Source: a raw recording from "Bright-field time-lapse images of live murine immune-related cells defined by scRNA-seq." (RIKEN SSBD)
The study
Single live mouse cells were filmed in bright field, then isolated by an automated cell picker and profiled by single-cell RNA sequencing, which gave each cell its type. One set covers three cell lines (T cell, leukemia, hematopoietic progenitor); the other covers primary blood CD4+ T, CD8+ T and B cells.

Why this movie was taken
It is one of many recordings in a collection pairing label-free movies of single cells with a sequencing-defined type; it was not chosen for any event. The cell was assigned to the T cell line; the three lines were imaged as a mixture (inferred from the file name). Single panel, greyscale transmitted light, one focal plane, Nikon Ti2-E, 20x objective. There is no reporter; brightness is optical contrast and depends on focus. 30 frames, 1 min apart, 0 to 29 min. The field is a 32 x 32 µm crop, enlarged 4x (bicubic) to 0.08 µm per pixel, so fine detail is limited; contrast is fixed, with no averaging or dropped frames. The crop appears re-centred on the cell (inferred), so travel cannot be read and neighbours or debris may shift with it. Any other cell in view is of unknown type. No treatment is recorded; medium, temperature and substrate are unknown.

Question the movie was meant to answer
What do the shape, outline and internal texture of this cell look like over 29 min, and do they change?

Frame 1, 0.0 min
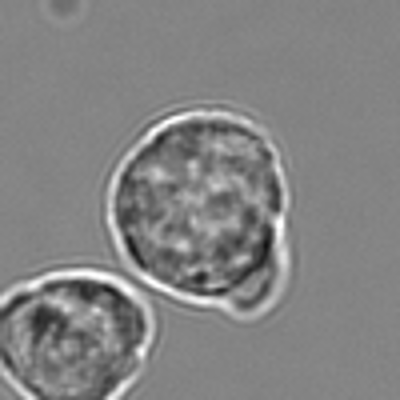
The subject is a mouse T-line lymphoid cell, filmed without label and later typed by its transcriptome. Cells like this are typically a large nucleus in a thin shell of cytoplasm, held round by an actomyosin cortex under the plasma membrane. Cortical tension squeezes the cytoplasm, and where the membrane detaches or the cortex weakens, pressure pushes out a bleb; actin then normally reassembles beneath it and myosin pulls it back, often within a minute or two. The movie asks how steady this outline and interior are over 29 min in an unperturbed cell.

At the start the cell is rounded, about 14 µm across, and intact, with a sharp continuous edge. It carries one smooth, dome-shaped protrusion, roughly 4–5 µm wide, about a quarter-turn around the margin from the side that faces its neighbour. The protrusion lacks the granular texture of the body, and the body's curved border continues across its base, so it is probably a bleb filled with organelle-poor cytoplasm; a blunt lamellipodium or uropod remains possible. One frame cannot say whether it is growing or retracting.

The mottled interior reflects refractive-index differences among organelles and probably chromatin, but no nuclear border can be assigned with confidence. A second cell of unknown type lies very close, perhaps in contact.

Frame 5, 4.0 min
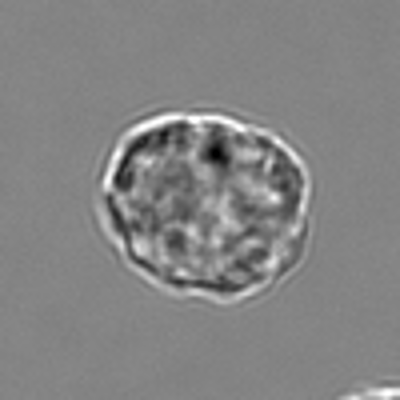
The T-line cell is blebbing repeatedly, so its cortex gives way and recovers at different sites on a timescale of about a minute. The first protrusion is gone from its site by 1 min, when a broader one sits elsewhere on the margin. At 2 min no large clear dome remains, only a low, granular bulge. By 3 min the cell has pushed out a much larger clear lobe, about 5–6 µm across, while the opposite margin is thin and crumpled over granular cytoplasm, probably slack membrane left by the earlier bulges. By 4 min the lobe is gone too, leaving thin clear crescents along a slightly angular outline.

The lobe at 3 min is smooth and organelle-free, with the body's border running across its base. This strengthens the bleb reading and argues against a stable uropod. Actomyosin probably rebuilds under each bare membrane and retracts it, while pressure breaks out elsewhere; cell rotation or a bleb travelling around the margin could also shift the sites between frames.

The cell stands clear of its neighbour from 1 min on, so any contact had ended by then; how long it had lasted before filming is unknown. The dark spot near the edge at 4 min is new and could be focus.

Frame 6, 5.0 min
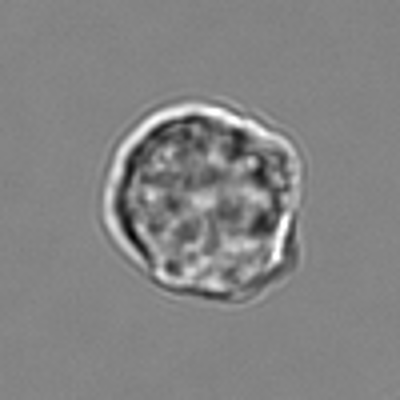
The T-line cell keeps blebbing, but more gently: no large clear lobe stands out at 5 min, and the activity is confined to two low bulges on neighbouring stretches of one side. One is a clear crescent under 2 µm deep, which was already a thin rim at this site at 4 min and is now more sharply set off from the body. Here the membrane probably lies away from the old cortex with only fluid cytoplasm between them.

The adjoining bulge is granular, with a dark curved boundary still visible inside it. Organelles may have flowed in as the old cortex broke down, which would make it an older bleb or one being retracted, although a fold of the body seen in projection could look the same.

The opposite margin has smoothed into a continuous arc, so the cortex there is probably intact. The dark spot from 4 min is gone, which fits a focus effect or a moving organelle rather than a lasting structure.

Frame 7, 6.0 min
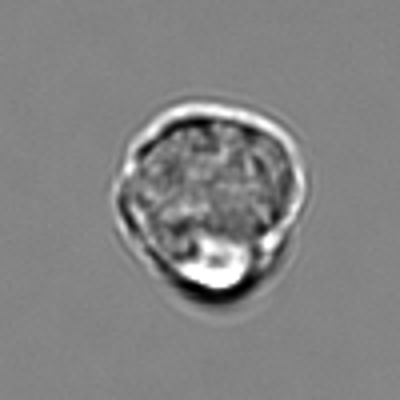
The T-line cell has reorganised its shape again within a minute, drawing into a blunt taper at one end while the granular bulge of 5 min is absorbed into a smooth arc. That fits retraction by a rebuilt actomyosin cortex, although rotation could also carry the bulge out of profile. The clear crescent beside it has dwindled to a narrow rim, while the flank across the taper now has a double contour, perhaps a new shallow separation of membrane from cortex.

The tapered end holds an intensely refracting patch, about 6 by 4 µm, edged by a thick dark band. The cell has probably pushed a rounded bulge or bleb out of the focal plane there, where it acts as a small lens; a tilt of the whole cell is an alternative. Brightness alone does not show condensed material or a vacuole. The body's mottling is fainter, which could be focus or moved organelles. The cell keeps a continuous edge, with no sign of rupture.

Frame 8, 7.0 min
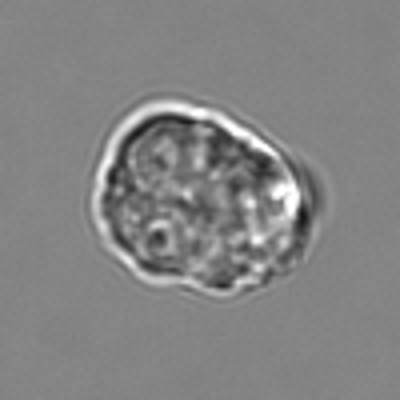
The T-line cell has changed shape again within a minute, lengthening into a lopsided oval about 17 by 15 µm whose blunt narrow end now points roughly a quarter-turn around from the 6 min taper. The intensely refracting patch has gone from the old site. A much smaller one, about 2–3 µm, sits at the new narrow end, again backed by a dark band. Either the first bulge was retracted and the cortex yielded elsewhere, or the cell rolled and carried a shrinking bulge with it; one-minute sampling cannot separate these. Such rapid loss supports a transient bulge acting as a lens over condensed material.

The flank that lay beside the old taper is now scalloped into low, granular bulges, probably small blebs or membrane folds left as the cortex contracts. Mottling is sharper throughout, and a ring about 2.5 µm wide with a dark core has come into view, perhaps a vesicle or a nucleolus; refocusing or rotation could reveal either. The edge stays continuous.

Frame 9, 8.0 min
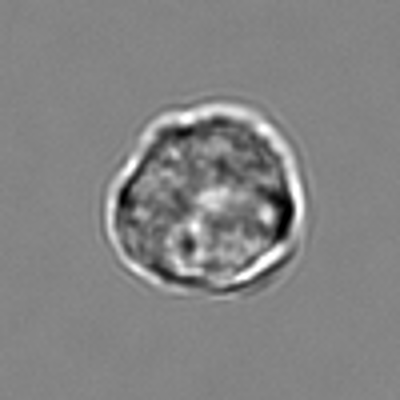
The T-line cell has pulled itself back toward a round shape, losing the blunt narrow end of 7 min and shortening from about 17 µm to roughly 15 µm in every direction. That fits a cortex under tension drawing in the bulge, although rolling that points the long axis toward the viewer could shorten the profile too. The granular scallops on the lower flank have given way to a straighter stretch, where a bright line with a thin outer rim about 1 µm deep probably marks a shallow bleb or membrane fold. The opposite margin, smooth a minute ago, is now gently angular, so the cortex is still being remodelled without throwing out a large lobe.

A dark core with a broken bright surround lies about 2.5 µm from where the ring sat at 7 min. It is probably the same structure, which favours a real organelle or nucleolus over a passing focus effect; modest cell rotation or internal flow could have moved it.

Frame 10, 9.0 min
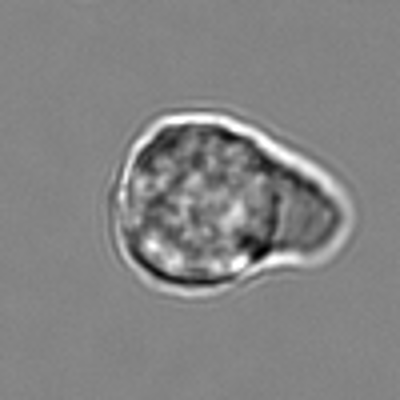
The T-line cell has broken the quiet of 8 min by pushing out a clear lobe that rivals the one at 3 min, about 6 µm long and 6–7 µm wide near its base, all within one frame interval. It emerges beside, rather than over, the shallow rim of 8 min, on about the stretch of margin that carried a small refracting bulge at 7 min and a thick dark edge at 8 min. The cortex there may already have been failing, perhaps with a bulge directed out of the focal plane, though modest rotation prevents a sure match.

The lobe is almost texture-free, and a dark curved boundary still crosses its base, probably the old cortex or the edge of the organelle-packed body holding granules back while fluid cytoplasm passes.

The body, now about 13 µm along this axis and smoother in outline, has probably given up some volume to the lobe. One side of the base is notched while the other runs straight into the body, making the lobe more tapered than a simple dome. A blunt, actin-driven pseudopod is therefore possible, but the clear content favours a bleb. The dark-cored structure can no longer be followed.

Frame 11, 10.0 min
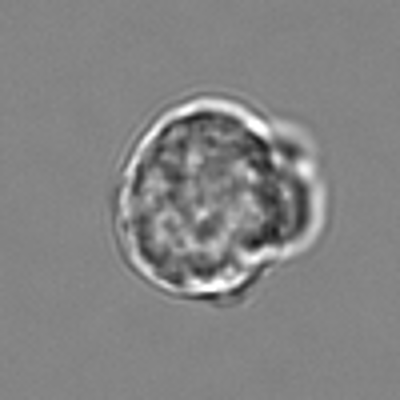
The T-line cell is drawing its large lobe back in at the place where it emerged, the first time one protrusion can be matched across two frames. The notch and dark patch at its base persist, while its reach beyond the body falls from about 6 to 3 µm. That loss within a minute fits actomyosin rebuilding under the membrane and pulling it home, and it supports the bleb reading over a lasting pseudopod; partial tilting out of the focal plane could also shorten it.

Retraction looks uneven. The flank that ran straight into the body at 9 min now carries a separate blurred bulge about 3 µm across, which is either a new bleb above or below the focal plane or part of the old lobe pinched off by local contraction. A faint blister about 1 µm deep also lifts from the lower margin. The body is rounder and about 1 µm taller, as expected if cytoplasm returned from the lobe.

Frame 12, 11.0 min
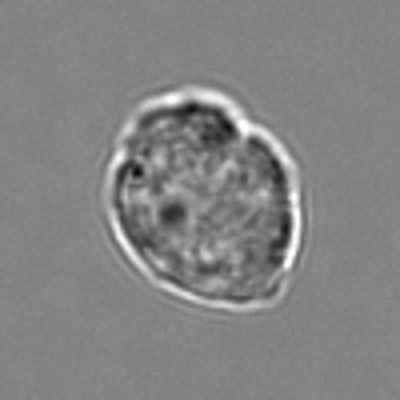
The T-line cell has taken its large lobe back into the body. At 11 min no clear protrusion stands beyond that flank, which is now one broad granular curve, and both the lower notch and the separate blurred bulge are gone. Retraction with organelles flowing into the old lobe fits best, though rolling could hide a remnant.

A new sharp cleft indents the margin near where the blurred bulge met the body, and a shallower dent faces it across the cell. Together they set off a blunt, granular cap about 9–10 µm wide. The cortex has probably contracted locally there, but a fold between two regrown bulges would look similar, and nothing here shows division. At the far end, a small clear corner less than 2 µm deep may be a new bleb.

Inside, a dark body about 2 µm across is now well defined, possibly the dark-cored structure seen earlier; its identity as vesicle or nucleolus stays open.

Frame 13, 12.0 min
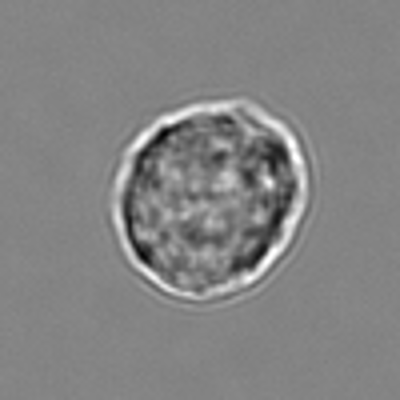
The T-line cell has let go of the constriction of 11 min and rounded up, its long axis shortening from about 18 to 16 µm while its width stays near 15.5 µm. The sharp cleft and the dent facing it are both gone, and no blunt cap remains. So the indentation was transient, most simply a local cortical contraction that relaxed or a fold that opened out, and it did not progress toward division. Rolling could also have turned it out of profile.

Close to where the cleft lay, the margin now shows a double contour about 3 µm long, with a clear sliver roughly 1 µm deep between its lines. Membrane has probably lifted off the cortex there as a shallow bleb, although a remnant of the fold would look similar. The small clear corner at the far end has gone, probably retracted.

The dark body can no longer be picked out and the mottling has rearranged throughout, which favours rotation or a focus shift over loss of a structure.

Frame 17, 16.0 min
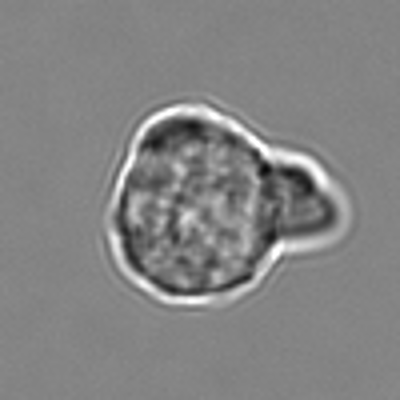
The T-line cell passed through another quiet phase, then spent two minutes building a large bleb, the first whose growth can be followed between frames. At 13 min the margin near the earlier double contour carried a broad, low granular bulge and the opposite flank was scalloped. By 14 min both had been smoothed into an oval, as expected of a recovering cortex. At 15 min a clear, blurred lobe stood about 3 µm out, and by 16 min it reaches about 6 µm.

The body has narrowed from about 15 to 13 µm along the lobe's axis, so cytoplasm has probably been driven outward by pressure. Its curved border still spans the lobe's base, probably the old cortex or the edge of the organelle-packed interior. Faint texture beyond it may be material entering, or actin reassembling, which bright field cannot distinguish. The size recalls the 9 min lobe, but rotation prevents matching the sites. The shallow rim and notch elsewhere at 15 min have smoothed out by 16 min.

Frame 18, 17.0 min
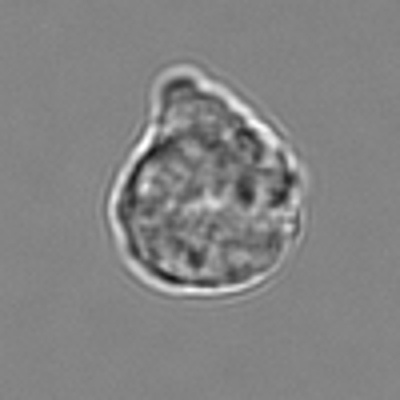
The T-line cell has taken in its large bleb within a minute and pushed out another about a quarter-turn around the margin. Where the 16 min lobe stood, the edge is now thin, broken and finely crumpled over dark patches, and the body has widened again from about 13 to 15 µm along that axis. Excess membrane is probably wrinkling as actomyosin pulls the lobe home and its cytoplasm returns, which favours retraction in place over rolling of the whole cell.

The new protrusion reaches about 4–5 µm and is lopsided. Its narrow tip is clear, but granular material already fills its broad base, and a long, straight shoulder runs from it back toward the old site. The bleb may therefore have travelled around the margin, with cortex reassembling behind it while membrane peeled away ahead; a separate new rupture is equally possible at this sampling.

The dark bodies inside the old site, about 2–3 µm across, could be organelles or membrane folds.

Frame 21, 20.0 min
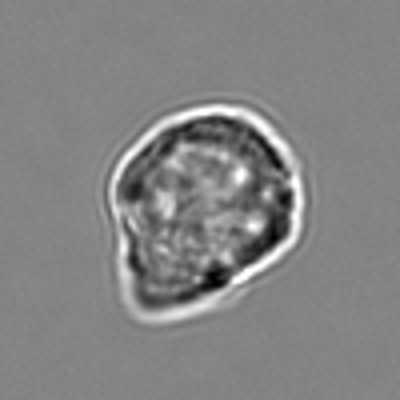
The T-line cell has finished one bleb cycle and started another on the opposite side. By 18 min the 17 min protrusion has sunk to a low crumpled cap over dark patches. Its edge is still thin and broken at 19 min and smooth by 20 min, so retraction outpaces the smoothing of the wrinkled membrane, as at the previous site.

Across the cell, a thicker clear rim ending in a small step at 18 min was probably early membrane detachment. By 19 min the cell has pushed out a blunt lobe there, stretching to about 20 µm overall. A dark spot near the step keeps its place beside the lobe's base through 20 min, which argues for new cortical failure over rolling of the whole cell.

This lobe is already granular at 19 min, with no clear border across its base, so organelles probably followed the fluid quickly; an actin-driven pseudopod is also possible. By 20 min it is shorter and broader, probably retracting. Brighter spots inside the body may reflect focus.

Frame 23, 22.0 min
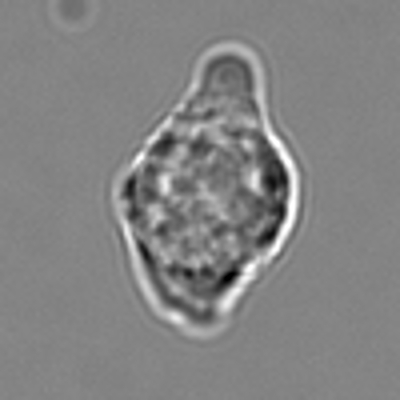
The T-line cell has grown a new bleb opposite its older lobe, stretching from about 19 to 23 µm, its longest shape so far. At 21 min this margin lifts into a low cap about 3 µm high with a dark curved boundary beneath, probably membrane leaving the old cortex. By 22 min the cap has become a steep, finger-like lobe reaching 5–6 µm. Its tip is clear while its base is banded and granular, so organelles are probably following the fluid through partly broken cortex; an actin-driven pseudopod is less likely but possible.

The older lobe, which had shortened by 20 min, does not go on to disappear. It persists through 22 min and its tip shifts about 3 µm around the margin, while the dark spot near its base moves little and the mottling of the body keeps its orientation, favouring lobe remodelling over rolling. By 22 min the lobe has narrowed, and a clear space separates its edge from a row of dark bodies. Either organelles have drawn back or membrane has detached again. No furrow suggests division.

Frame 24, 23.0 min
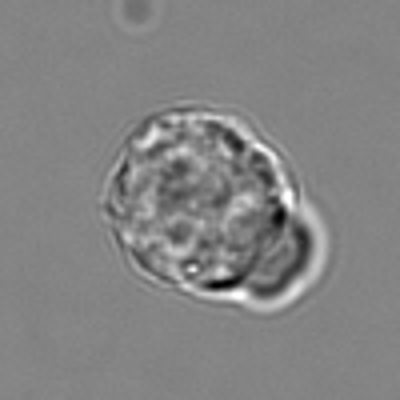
The T-line cell has collapsed its two-ended shape within a minute. The 5–6 µm finger is gone, the older lobe opposite no longer stands at its site, and the body has rounded to about 15 µm across. The finger's rapid loss fits bleb retraction by a rebuilt actomyosin cortex; the thin, partly doubled margin over that side is probably slack membrane settling back.

A broad, clear lobe about 5 µm deep now bulges roughly a sixth of a turn from the older lobe's site, in the direction that lobe's tip had already been drifting. The dark curved border of the body runs across its base, probably the old cortex or the edge of the organelle-packed interior, so this looks like fresh membrane detachment. Cytoplasm returning from the finger could have helped fill it, but the older lobe travelling around the margin, or the cell rolling, would look similar. Faint curved lines inside may be cortex remnants or membrane folds.

A bright, dark-rimmed spot about 1 µm across near the lower margin could be a vesicle, lipid droplet or focus effect.

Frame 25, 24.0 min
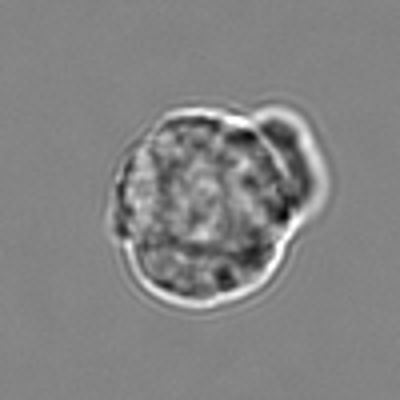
The T-line cell has drawn in its lower lobe within a minute and raised another on the neighbouring stretch of margin, about a sixth of a turn away. The old site is now a smooth, flattened edge, which fits retraction by a rebuilt cortex. The new lobe is broad and shallow, about 9 µm along the margin and 3 µm deep. A thin bright line continues the body's outline partway across its base, then gives way to granular material. The line is probably the old cortex or the edge of the organelle-packed body, with organelles perhaps entering where it ends.

A dark patch that bordered one end of the old lobe now borders the adjacent end of the new one. If it is the same structure, the bleb travelled past it, peeling membrane ahead while cortex healed behind; a separate rupture or rolling remains possible.

A step on the opposite flank and a dark band inside set off a smooth lower cap, perhaps by local contraction or a fold. The small bright spot is gone, so it may have been a focus effect or moved.

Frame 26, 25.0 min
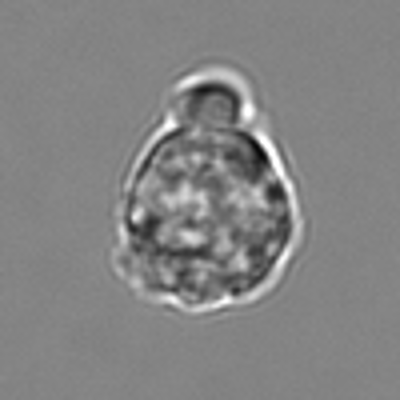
The T-line cell has absorbed its shallow lobe within a minute and pushed out a narrower, steeper bleb about a sixth of a turn farther around, about 5 µm tall and 6–7 µm wide. The old site is now a smooth, nearly straight flank, consistent with retraction by rebuilt actomyosin. This is the third successive shift of similar size in the same direction since 22 min, which strengthens the idea of a bleb travelling around the margin as membrane peels ahead and cortex heals behind. Separate ruptures remain possible. A dark band inside the body and a dark spot near the old lobe keep roughly their places, arguing against rolling by that amount.

The new bleb is mostly clear. The body's border curves across its base but fades midway, so the old cortex may be partly open there. The far margin, smooth at 24 min, is now scalloped, with a low granular bulge at one side, perhaps membrane wrinkling under renewed contraction or small blebs. The step on that flank has smoothed out, so it did not develop into a furrow.

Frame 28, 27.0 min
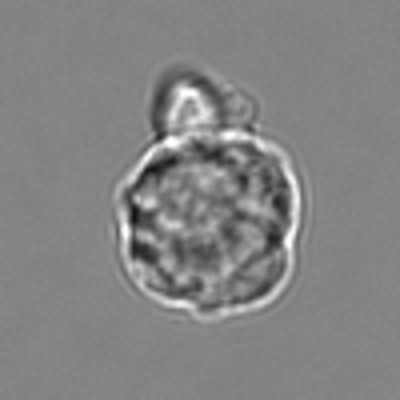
The T-line cell first enlarges its bleb, then closes its body off beneath it. By 26 min the lobe reaches about 6 µm and the body tapers into its base, where the old border has given way to granular, faintly banded material. The cortex there has probably opened, letting organelles follow the fluid. By 27 min the body has rounded to about 15 µm, with a strong edge running across the base, as expected if cortex reassembled and contracted there.

The lobe persists, but its contrast has inverted to a bright core with a dark rim, so it has probably lifted out of focus; whether its neck stays open is unclear. A faint bulge about 3 µm across beside it could be a new bleb or a piece of the lobe.

Marks on both flanks hold their places, arguing against rolling. The lobe keeping its site for three frames weakens the idea of steady travel around the margin. The granular side bulge has gone, while a notch and internal line now mark a low bulge or fold at the far end.

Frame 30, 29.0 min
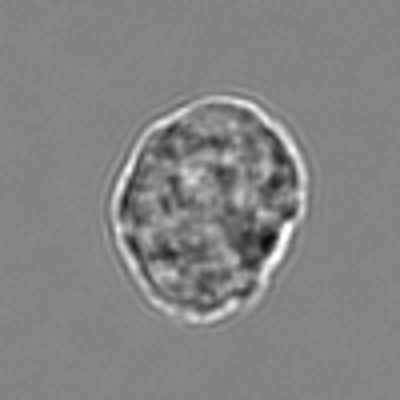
The T-line cell ends the movie by taking back the lobe that had held its site since 25 min. At 28 min the remnant stands only about 3–4 µm proud and is granular, above a thick bright band at its base. By 29 min that end is a smooth cap continuous with the body, now about 18 by 15 µm. Cortex has probably rebuilt and pulled the lobe home, with organelles mixing back in; rolling could hide a remnant. The small bulge beside it is gone by 28 min.

The notch and internal line at the far end had also smoothed out by 28 min. At 29 min a step and flattened stretch, backed by a dark patch, mark the flank close to where that notch lay, so this region may be contracting or folding again.

Over 29 min the outline and texture keep changing through reversible blebbing, with no visible rupture, lasting shrinkage or division. The trigger remains unknown: this could be a normal state of some cells of the line or a response to handling, and early apoptosis cannot be excluded.

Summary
This T-line cell behaves like a pressurised body held by a contractile cortex that repeatedly gives way and heals. Probably membrane detaches or cortex weakens, cytoplasm pushes out a clear bleb, organelles sometimes follow, and rebuilt actomyosin draws it home. Neither actin nor myosin is labelled, so this mechanism comes from other cells [PMC9337749].

The cell already carried a lobe at 0 min and showed larger ones at 3 and 9 min; the 9 min lobe shrank at its own site by 10 min and was absorbed by 11 min. Between bursts it was nearly round, as at 8 and 12 min. From 15 min blebbing became almost continuous: lobes about 3 µm or taller stand out in 13 of the last 15 frames, against 3 of the first 15. One grew to 16 min and was replaced by another about a quarter-turn away at 17 min. Two opposite lobes stretched the cell to about 23 µm at 22 min, but it had rounded, with one clear lobe, by 23 min. A last lobe held its site from 25 min and was absorbed by 29 min.

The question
The movie answers the outline part clearly. The cell alternates between a rounded body about 14–16 µm across and shapes with one or two lobes, often within one minute (8, 9, 12, 16, 22, 23 and 29 min). Clear lobes are distinct from the granular body at 0, 9 and 23 min, and no lasting rupture, furrow or shrinkage is seen.

It answers the texture part only partly. The mottling rearranges throughout, but one focal plane cannot separate organelle movement from rolling or focus, and no nuclear border is certain. Three other recordings of this line show round or gently dented cells with no lobe taller than about 3 µm, so vigorous blebbing is not shared by every cell of the line. The trigger is unknown. In primary cytotoxic T cells, blebs were absent from controls and appeared when the actin nucleator subunit Arp3 was depleted, so a weakened cortex is one candidate [PMC7028084].

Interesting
1. From 19 to 25 min a lobe shifted in one direction around the margin, slowly to 22 min and then by about a sixth of a turn per minute, covering about two-thirds of the circumference before holding its site to 27 min. A bleb may travel as membrane peels ahead and cortex heals behind. The body kept its orientation from 19 to 22 min, which argues against rolling then; later the texture changes too much to tell. Confidence is moderate to 22 min and low to moderate after, because in Arp3-depleted T cells blebs expand in about 19 s and retract in about 32 s [PMC7028084], so separate blebs could come and go between frames. Imaging every 1–2 s with membrane and F-actin labels would distinguish them.

2. The edge stayed thin and crumpled at former lobe sites (17–19 min) and smoothed by 20 min; a similar crumpled stretch appeared at 3 min. Excess membrane may outlast retraction and ease the next bleb; a model predicts such wrinkling when cortex shrinks faster than membrane [PMC4632591]. The wrinkling is fairly clear, the role speculative. A membrane-tension probe, with myosin II inhibited by a blebbistatin variant suited to live imaging, could test it.

3. The cell's projected area rises and falls with its lobes, between about 185 and 215 µm², but shows no clear trend once lobes are allowed for: it is about 207 µm² both at 1 and at 29 min, and the rounded body stays about 14 µm across. Cytoplasm is probably shared between body and lobes without lasting swelling or shrinkage, which gives no support to apoptotic volume loss but does not exclude an early stage. Three-dimensional volume imaging, with annexin V and a viability dye, would help.

